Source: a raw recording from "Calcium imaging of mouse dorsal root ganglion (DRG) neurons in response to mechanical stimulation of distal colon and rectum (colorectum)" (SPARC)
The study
The authors image sensory neurons in ex vivo mouse DRGs still connected to the colorectum, to characterise responses to mechanical and chemical stimulation of the gut and map where the responding neurons lie.

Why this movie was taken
It is one of many recordings made across ganglia, mice and stimuli. This one is an L6 DRG of mouse 20200917 (saline group); the file name gives the stimulus as graded colorectal distension (steps from 15 to 60 mmHg). "Lyr3" probably means a third focal layer. VGLUT2 sensory neurons express GCaMP6f (brighter when calcium rises); widefield. Only a small share of a ganglion's neurons serve the colon. Left: fluorescence as deposited, reduced in size. Right: the same field aligned, showing each spot's rise over its baseline relative to its surroundings (black none, white 7%), lightly smoothed in space and time; it hides field-wide changes, and movement, focus shifts or debris can light it up. Rings or crescents there are probably dust. 175 frames, one in 7 of 1225, so brief events may be missed. No time stamps (complete recordings of this series last about 30 to 35 s); stimulus onsets and scale are not recorded. It was not chosen for its content and may be uneventful.

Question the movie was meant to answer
Do any neurons in this ganglion change calcium during colorectal distension, and if so where and when?

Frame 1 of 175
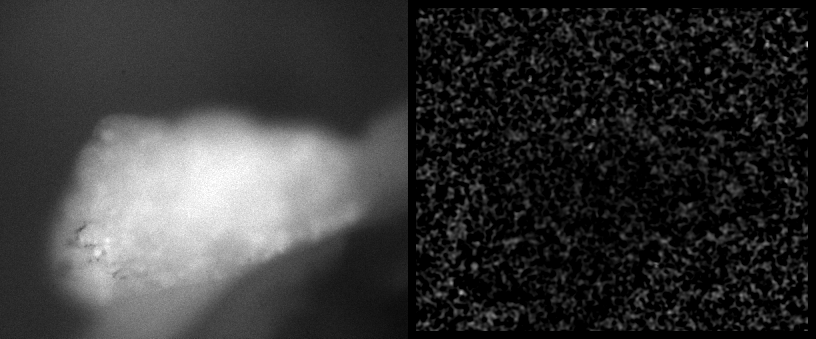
The L6 dorsal root ganglion houses the cell bodies of sensory neurons, each with a single axon that splits toward the periphery and the spinal cord. Fewer than a tenth of its neurons reach the colorectum, yet in an earlier mouse preparation of this kind L6 held about 91% of the lumbosacral colorectal afferents recorded (PMC6513768). When distension stretches the gut wall, mechanically gated channels in their endings depolarise, and spikes travel to the ganglion. Spikes that invade the cell body open voltage-gated calcium channels, and GCaMP6f in the VGLUT2 neurons brightens; its slow decay lets a train of spikes build into a sustained rise. In that study low-threshold afferents joined at 15 mmHg and high-threshold ones, probably including nociceptors, from 30 mmHg upward.

At this moment no neuron stands out as active. The ganglion glows from resting GCaMP6f and tissue autofluorescence, with light from deeper cells merging into a haze; rounded bumps along its margins are probably individual cell bodies, and paler tissue leaving it is probably nerve or root. The activity map carries fine speckle over ganglion and empty bath alike, somewhat weaker over the brighter ganglion, as camera noise should be. A few bright spots near one end are steady brightness so far, not evidence of firing.

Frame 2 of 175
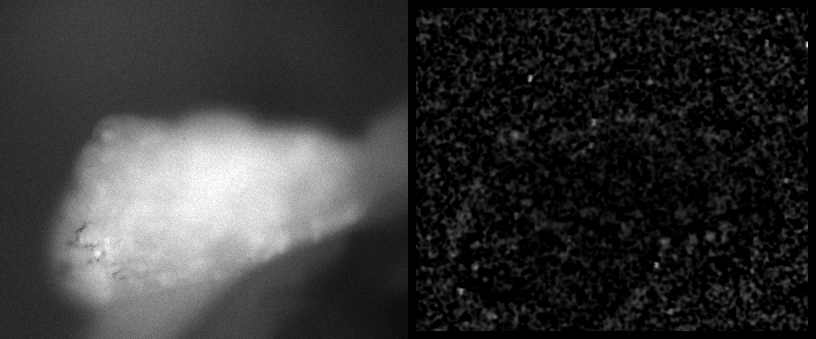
No neuron has clearly responded yet, so either the gut wall is not being stretched or any afferents it drives fire too little to raise calcium in their cell bodies measurably in this focal layer. A row of faint, roughly cell-sized patches has appeared along the ganglion margin where the rounded bumps lie. They could be small calcium rises in neighbouring neurons, but the opposite margin and the far-end margin glow weakly at the same time. Separate neurons would not light the ganglion's whole outline together; tissue sitting at a slightly different position or tilt from its average would, and the bumpy edge would then appear as a row of beads. The sharper pinpoints are smaller than these patches and also occur over the empty bath, so they are not neurons. The bright spots near one end of the ganglion are unchanged, which still suggests steady fluorescence there.

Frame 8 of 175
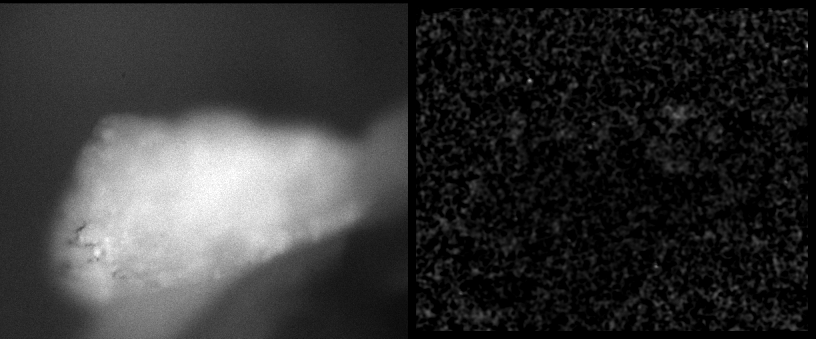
The ganglion is starting to be pulled sideways, probably by the first pressure step reaching the gut, while no neuron shows a convincing response. The blank strip that has just opened along the image border marks the shift, because the deposited image is held in register with the tissue. Recordings from two other layers of this ganglion and from an S1 ganglion of another mouse jump at this same frame, which chance contractions, handling or drift would not do. A timed stimulus would, so this is probably the start of the 15 mmHg step, acting through the attached nerve.

The faint patches along the bumpy margin have sunk back into the speckle. Over the last few frames a diffuse brightening has built up at the opposite margin, toward the end where the nerve or root leaves, with a weaker patch just inside the ganglion. A deep neuron starting to fire could look this blurred, but the patch straddles the ganglion's edge beside a darkened area, so the movement is the likelier source.

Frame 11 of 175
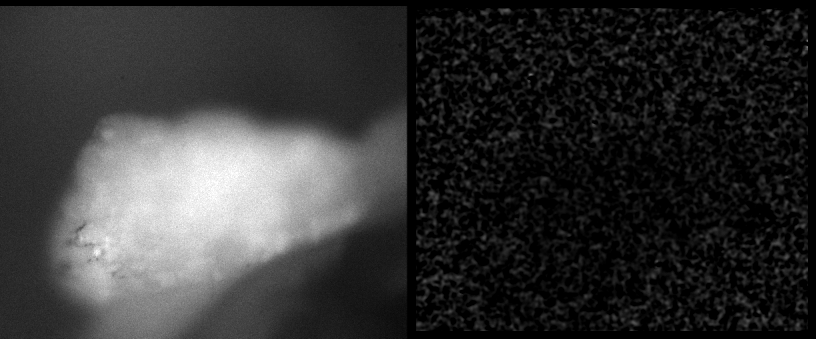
The ganglion has come to rest in its shifted position, and no neuron is firing detectably. The diffuse brightening at the margin near the nerve or root exit has faded into the speckle, and so has its weaker partner inside the ganglion. The fade took roughly half a second. GCaMP6f can dim that fast after a few spikes, so speed alone does not rule out a brief response, but a neuron held active by sustained stretch should have stayed bright.

The pattern fits movement better. Both patches faded together just as the blank strip stopped widening, and the ganglion also turned by about a third of a degree before settling. If this is the 15 mmHg step, the gut is now being held stretched, a pressure at which low-threshold colorectal afferents already fire in other recordings (PMC6513768). None of them is visible in this layer.

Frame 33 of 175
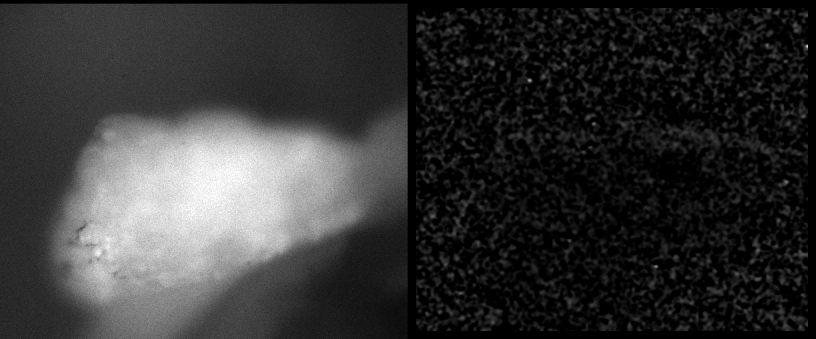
The gut is probably held at its first pressure step through most of this interval and then released, and the sensory neurons stay silent throughout. The ganglion keeps its shifted position almost without change until about frame 31, some 24 to 25 frames after the displacement began. In an earlier study with this preparation each pressure step lasted five seconds (PMC6513768), which would fit a 35-second recording. No cell body brightens and holds above the speckle, so this stretch has not driven detectable sustained firing in this layer.

At the end the ganglion springs partly back. The blank strip narrows, and a faint band forms along the margin near the nerve or root exit with a darkened zone just inside it. The band runs as a continuous strip toward the nerve and spans far more than one cell body, as a tissue edge moving back would; a firing neuron should give a rounded spot. The other layers of this ganglion move back within a frame or so of this one, which again points to the stimulus.

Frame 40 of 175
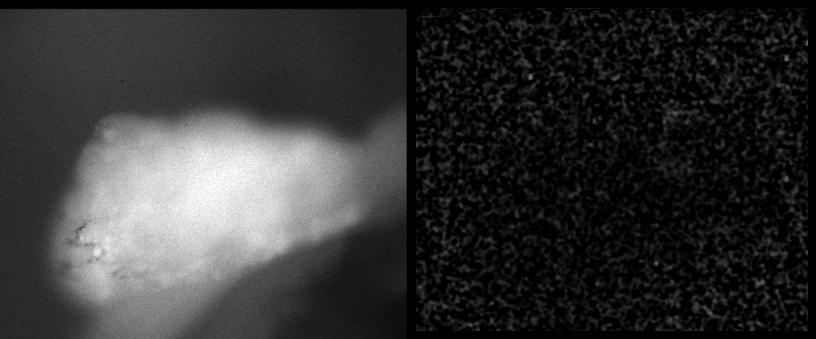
The gut is probably being stretched again: after a rest, the ganglion jumps sideways a second time, and its neurons remain quiet. No rounded, cell-sized rise appears and holds.

The band along the margin near the nerve or root exit lasted through the rest, only slightly weaker, and disappeared within about two frames as the blank strip suddenly widened again. It therefore marks the tissue's unstretched posture rather than a fading calcium signal. The jump comes about 32 frames after the first, and recordings from other layers and another mouse jump at the same frame, so it is probably the 30 mmHg step. A fainter pair of patches replaces the band, one on that margin and a weaker one just inside the ganglion, much like the pair seen at the first jump. The marginal patch has an unusually straight side and squared corner, which a cell body would not give. A scattered signal from a deep neuron cannot be excluded, but its recurrence with each jump argues against it.

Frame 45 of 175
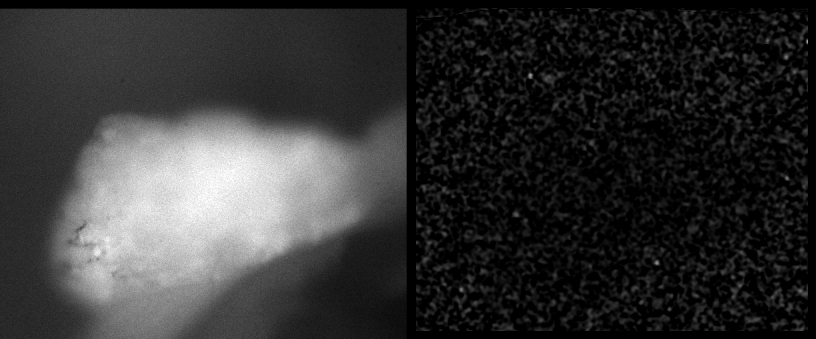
The sensory neurons stay at rest through this interval, about one second if the recording has the usual length. The marginal patch near the nerve or root exit has largely gone by the next frame. The weaker patch inside the ganglion lingers, brightens slightly again and then sinks into the speckle.

The two patches did not fade together this time, so a small calcium rise in a deep neuron beneath the inner patch is slightly harder to dismiss. But this patch is broad, ragged and barely above noise, and it never condenses into a rounded cell body, so residual movement remains the better explanation. A neuron held active by steady gut stretch should have kept its GCaMP6f bright.

One persistent pinpoint lies near the bumpy margin where cell bodies sit, but it is smaller than they are and has a twin over the empty bath, so it is probably a camera or dust artefact.

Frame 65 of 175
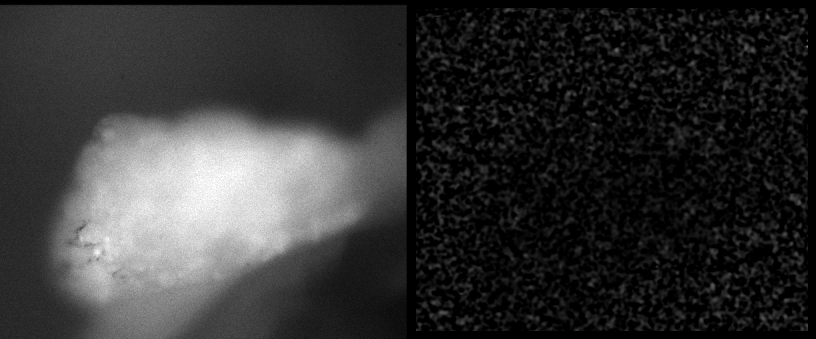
The sensory neurons stay at rest through the rest of what is probably the 30 mmHg step, three to four seconds of held displacement. No rounded, cell-sized calcium rise appears. This pressure is noxious to mice and recruits high-threshold as well as low-threshold colorectal afferents in other recordings (PMC6513768), so any in this layer are firing too sparsely for GCaMP6f to build up in the cell body, or few lie here.

The interval ends as the ganglion moves back. The blank strip narrows about 25 frames after the second jump, as it did after the first, and the margin near the nerve or root exit begins to brighten weakly, as it did at the previous release.

The pinpoint near the bumpy margin can now be dismissed as neuronal activity. It holds almost steady and then vanishes together with its counterparts over the empty bath, just as the tissue moves. Separate neurons would not switch off in step with spots outside the tissue, so these are camera or dust marks displaced by alignment.

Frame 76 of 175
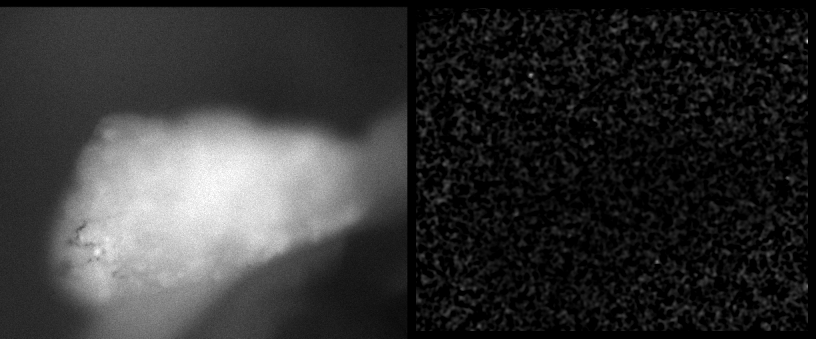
The gut probably rests between steps and is then stretched a third time, and the sensory neurons show no sustained response to either change. During the rest the band along the margin near the nerve or root exit returns clearly with its darkened zone and holds for about six frames, marking the ganglion's unstretched posture. It fades around frame 72 to 73 as the blank strip widens again. Other layers and another mouse's ganglion jump at that same frame, so this is probably the third pressure step, about 45 mmHg.

The nearest thing to a response is one small, rounded patch just inside the bumpy margin toward the nerve or root exit. It brightens by about 1.6% near frame 71, fades over the next frame or two and is lost as the ganglion moves. Its size and shape fit a cell body better than the earlier broad patches did, so one neuron may have fired a few spikes. But it barely exceeds the speckle and precedes the third step, so it is not a response to it. It would have to recur in the same place to count.

The pinpoints return both over tissue and over the bath, supporting a camera or dust origin.

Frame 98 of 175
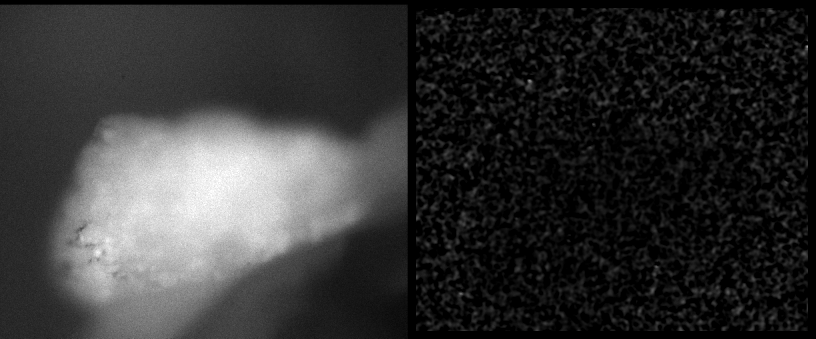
The gut is probably held at the third pressure step for most of this interval, and the sensory neurons stay at rest. The ganglion keeps its shifted position until about frame 97, again about 25 frames after the jump. The small rounded patch inside the bumpy margin does not recur, so that single brief candidate remains unsupported. If the colon is stretched, its afferents are not delivering enough spikes to the cell bodies in this layer to build a detectable GCaMP6f rise. With colonic neurons so sparse, this layer may also simply contain few of them.

The speckle is weaker over the bright middle of the ganglion than over the bath, so a modest sustained rise in relative brightness should be easier to see there, though haze from other layers could still dilute it.

By the end the ganglion slips back. The blank strip narrows, the margin near the nerve or root exit just begins to brighten, and the pinpoint over the bath and its counterpart at the bumpy margin shift together, confirming that they are not cells.

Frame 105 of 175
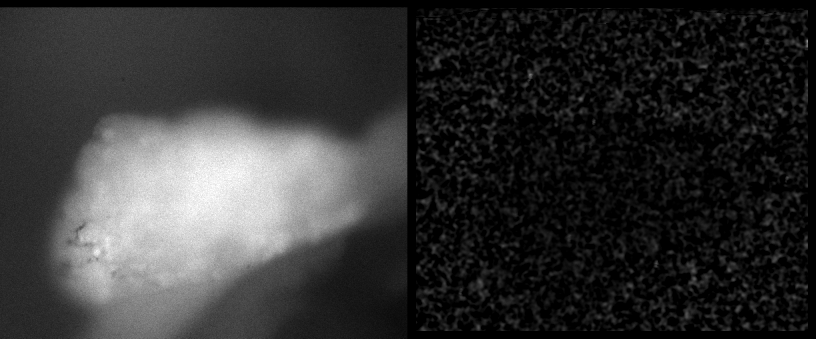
The gut is probably resting between pressure steps, and the sensory neurons stay at rest too, with no rounded, cell-sized calcium rise that appears and holds over roughly another second.

Near the nerve or root exit, a faint strip along the margin and a darkened zone just inside it are present for about five frames, then sink back into the speckle. This is the pattern seen in the earlier rests, somewhat weaker, so it marks the ganglion's relaxed posture rather than firing. A sharp spot over the nerve or root also comes and goes. It is too small for a cell body and lies where axons, not cell bodies, are expected, so it joins the other pinpoints as a probable artefact.

At the end the blank strip begins to widen, again about 32 frames after the previous jump, so a fourth step is probably starting. A faint patch just inside the bumpy margin appears with it and barely exceeds the noise, so it does not count as a response unless it persists.

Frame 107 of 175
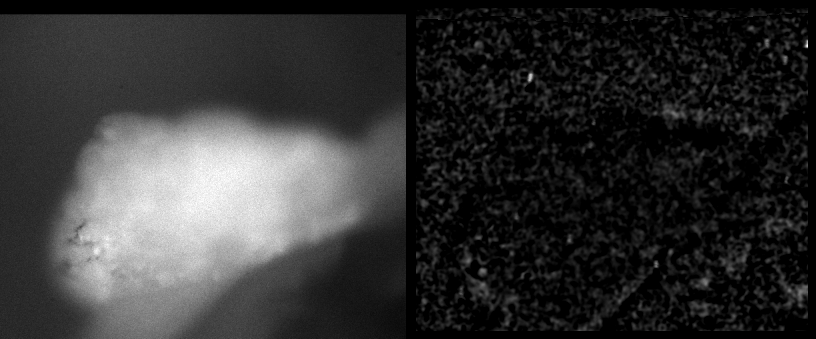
The ganglion is pulled sideways abruptly and further than before, probably by the fourth and highest pressure step, about 60 mmHg, while its neurons show no convincing firing. It slides by about 4% of its own length, roughly twice the earlier jumps or more, and turns by about half a degree. Recordings from other layers and another mouse jump at the same frame, so a timed stretch is much likelier than handling, drift or a chance contraction.

Several sites light up together within one or two sampled steps: a patch with a darkened zone inside it along the margin near the nerve or root exit, a thin straight line along the edge of the paler tissue beneath the ganglion, and diffuse patches beyond it. Lines and patches outside the cell-body region cannot be somata firing. They suggest that the attached tissue moved or tilted differently from the ganglion, so that one alignment could not correct both. Some of the dark crevices at the far end also blur, as a tilt through focus would cause.

One small rounded spot there, among the crevices, is roughly cell-sized. It arose with the shift in sharply textured tissue, so displacement is likelier than a calcium rise.

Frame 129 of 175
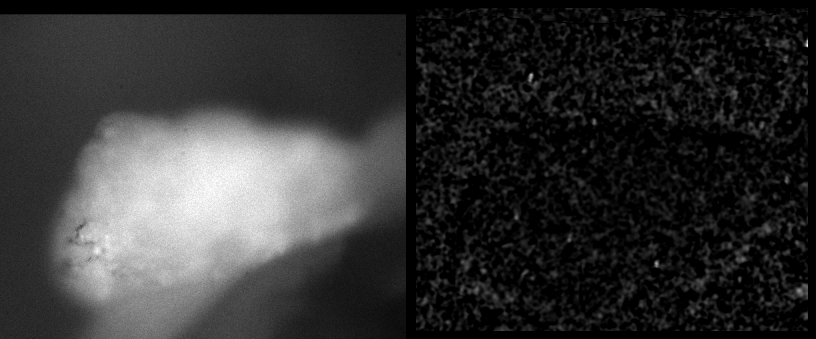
The gut is probably held at its highest pressure, and the ganglion stays fully displaced for the whole interval, roughly four more seconds, without any neuron showing convincing sustained firing. The straight line along the paler tissue, the darkened zone at the margin near the nerve or root exit and the patches beyond the ganglion all persist, wavering, and weaken only at the last frame. Such a steady hold fits sustained tension through the nerve from a distended colon; slow drift would not hold and stop so sharply.

Two small sites deserve mention. The rounded spot among the far-end crevices stays raised but keeps changing shape, as displaced bright texture would. A second cell-sized patch, between the crevices and the paler tissue, holds about 1% brighter through the step. A neuron firing tonically at high pressure could look like this. But it rose within a frame or two of the displacement, similar bright and dark pairs surround it, and it is weaker than the 3% rise used to call a response in an earlier study (PMC6513768), so movement is the likelier cause.

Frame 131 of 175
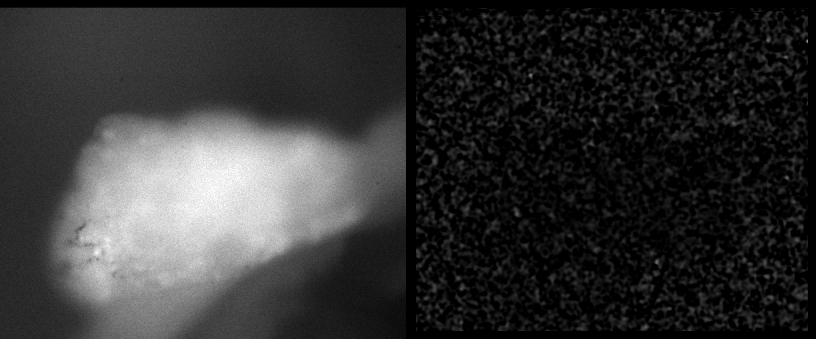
The gut has probably been released from its highest pressure: the ganglion slips abruptly back toward its earlier position, and its sensory neurons show no calcium response as it does so. Over two sampled steps, less than half a second, the blank strip narrows by about half. The darkened zone at the margin near the nerve or root exit, the line beneath the ganglion and the patches beyond it all sink toward the speckle. The weak cell-sized patch near the far-end crevices drops with them, as abruptly as the tissue edges, which favours movement over calcium there too. Separate neurons would not lose GCaMP6f signal together along tissue edges. The pinpoints over bath and tissue dim in parallel, as expected of dust or camera marks.

The displacement lasted about 24 to 25 frames, close to five seconds, like the three before it. Other layers of this ganglion and another mouse's ganglion spring back within a frame or so of this one. No cell body brightened and held convincingly during the step or at its end, so this stretch produced no clear sustained firing in this layer.

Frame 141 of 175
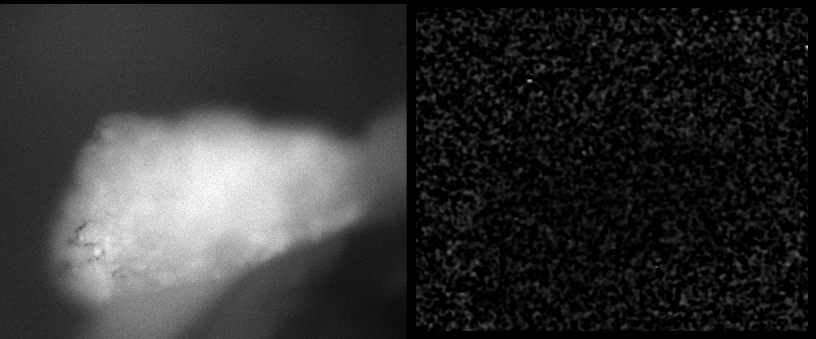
The sensory neurons remain at rest over roughly two more seconds, and the ganglion creeps slowly back after its abrupt release. The blank strip goes on narrowing in small steps, a slow recoil that a viscoelastic gut wall and nerve could produce. A faint, ragged patch returns to the margin near the nerve or root exit for a few sampled moments, with a darkened zone inside it, then sinks toward the speckle. It is broad and lies where every rest between steps has shown it, so it marks the tissue's readjustment rather than a neuron's calcium rise.

With the large displacement over, a rounded, cell-sized GCaMP6f rise should be easier to recognise, yet none appears. The release of the highest pressure step has left no lingering calcium in cell bodies here, which fits neurons that never fired strongly. The brightest point at the end is the familiar one over the bath, so it is not a cell.

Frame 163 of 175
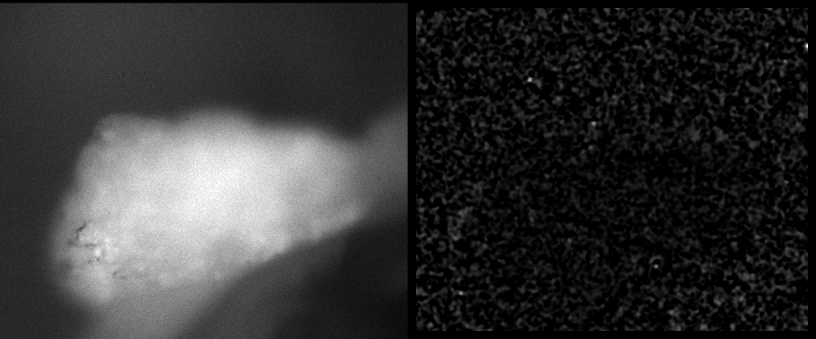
The sensory neurons remain at rest for probably about four more seconds, with no rounded, cell-sized rise that brightens and holds. The gut is probably no longer stretched, since no further jump occurs, so this also shows no obvious delayed or spontaneous firing in this layer.

The ganglion is still creeping slowly back toward its starting position, as the blank strip keeps narrowing. A faint, ragged patch appears at its far-end margin, beside the dark crevices, wavers and is present again at the end. At the opposite end, the margin near the nerve or root exit shows a weak, broken strip in the later moments, with a darkened zone just inside it. The same two margins glowed before the first displacement, so weak rises at both ends suit a slow return to that posture better than firing, although the far-end patch is close enough to cell bodies that a weak response there cannot be fully excluded.

The sharpest spots are the familiar pinpoints, and one over the ganglion has become a tiny ring, as expected of dust.

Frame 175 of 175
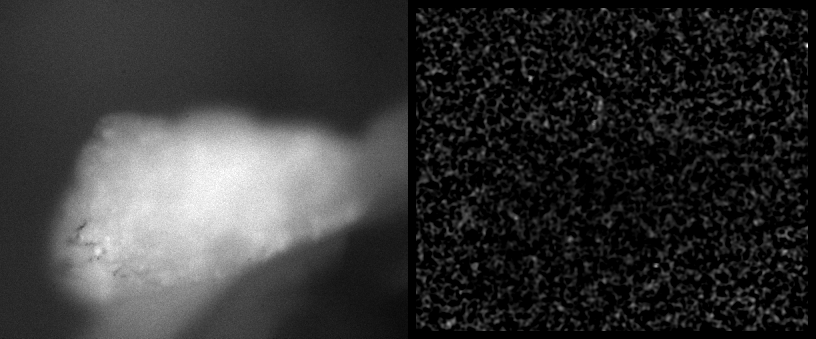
The sensory neurons end the recording at rest, with no rounded, cell-sized calcium rise in these last two seconds or so. The ganglion has crept back to about its starting position: the blank strip closes. The strip along the margin near the nerve or root exit strengthens briefly, then weakens and wavers beside its darkened zone, and the far-end patch never sharpens into a cell body. In the final frame the speckle coarsens over ganglion and bath alike, probably because smoothing has fewer frames to average there. A small elongated patch on the margin opposite the bumps appears only then, beside a familiar pinpoint, so it is not a credible response.

Across the movie the ganglion was displaced four times, each for about five seconds, most probably by four rising pressure steps, yet no neuron in this layer shows a convincing calcium change during any of them. The ganglion's overall glow only falls slowly, by about 2%, with no population-wide rise at any step. Colonic neurons may lie in another layer, or fire too sparsely or briefly to be caught by this sampling, so this silence cannot show that they are insensitive to stretch.

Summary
The L6 ganglion houses the cell bodies of sensory neurons, a few of which should serve the colorectum. Gut stretch opens mechanically gated channels in their endings; spikes that reach the cell body admit calcium and brighten GCaMP6f. In this movie no cell body convincingly brightens and holds, and the neurons in this layer look at rest throughout.

The ganglion itself moves, and its movement probably records the stimulus. It is displaced sideways four times and held: frames 8–31, 40–64, 73–97 and 105–129. Each hold lasts about 25 frames, with rests of about 8 frames. In an earlier study with this preparation distension was given as 5-second steps of 15, 30, 45 and 60 mmHg (PMC6513768). On that clock the recording lasts 35 s and the steps begin near 1.4, 7.8, 14.4 and 21 s. The last displacement is by far the largest, about 4% of the ganglion's length. The ganglion then creeps back to its starting position. Two other layers of this ganglion and an S1 ganglion from another mouse jump at the same frames, so chance contraction, handling or drift is unlikely.

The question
No neuron in this layer shows a convincing calcium change during four probable distension steps, so there is no response to place. The patches and strips at the ganglion's margins follow its position: one pattern at rest (frames 2–7, 33–38, 66–71, 99–103 and after 131), another at the highest step (106–129). The nearest candidates are a rounded patch inside the bumpy margin near frame 71, which fell in a rest and did not recur, and a patch near the far-end crevices that held about 1% brighter through the last step but rose and fell with the displacement. While the ganglion was still, brief cell-sized rises were no larger than the dips. Some cell-sized rises of about 3% lasting two seconds would probably have been seen, and one of about 4% is visible in the S1 recording; weaker or briefer firing could be missed. The movie cannot show that the neurons are insensitive to stretch: only one frame in seven was seen, haze dilutes single cells, and colonic neurons may lie in another layer.

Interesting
1. Stretching the gut appears to tug the ganglion through its nerve, and the tug gives the missing stimulus clock. Confidence is high that the movement is timed by the protocol, moderate that pressure itself pulls and on the pressure assigned to each hold. A contraction is less likely if the bath contained nifedipine, as in the earlier study (PMC6513768). Filming colon and ganglion together with a pressure trace, or clamping the nerve between them, would test this.

2. The silence is notable because L6 held about 91% of the colorectal afferents recorded in that study, and about 70% of those responded to distension (PMC6513768). They make up under a tenth of L6 neurons, so this layer may hold few in focus; poor conduction, viability or expression could look the same. There is also no obvious spontaneous activity, which in vivo imaging found in about 10% of neurons in control mice (PMC11017743). Confidence is moderate for the absence of large sustained rises, low for the reason. Nerve stimulation, then high potassium, would check conduction and cell health.

3. Steady bright spots cluster beside dark crevices at the far end. They might be calcium-loaded injured neurons near torn tissue, strong expressers or autofluorescent material. Confidence is high that they persist, low on identity. Imaging at wavelengths that do not excite GCaMP, a dead-cell dye and GCaMP-negative ganglia would separate these.

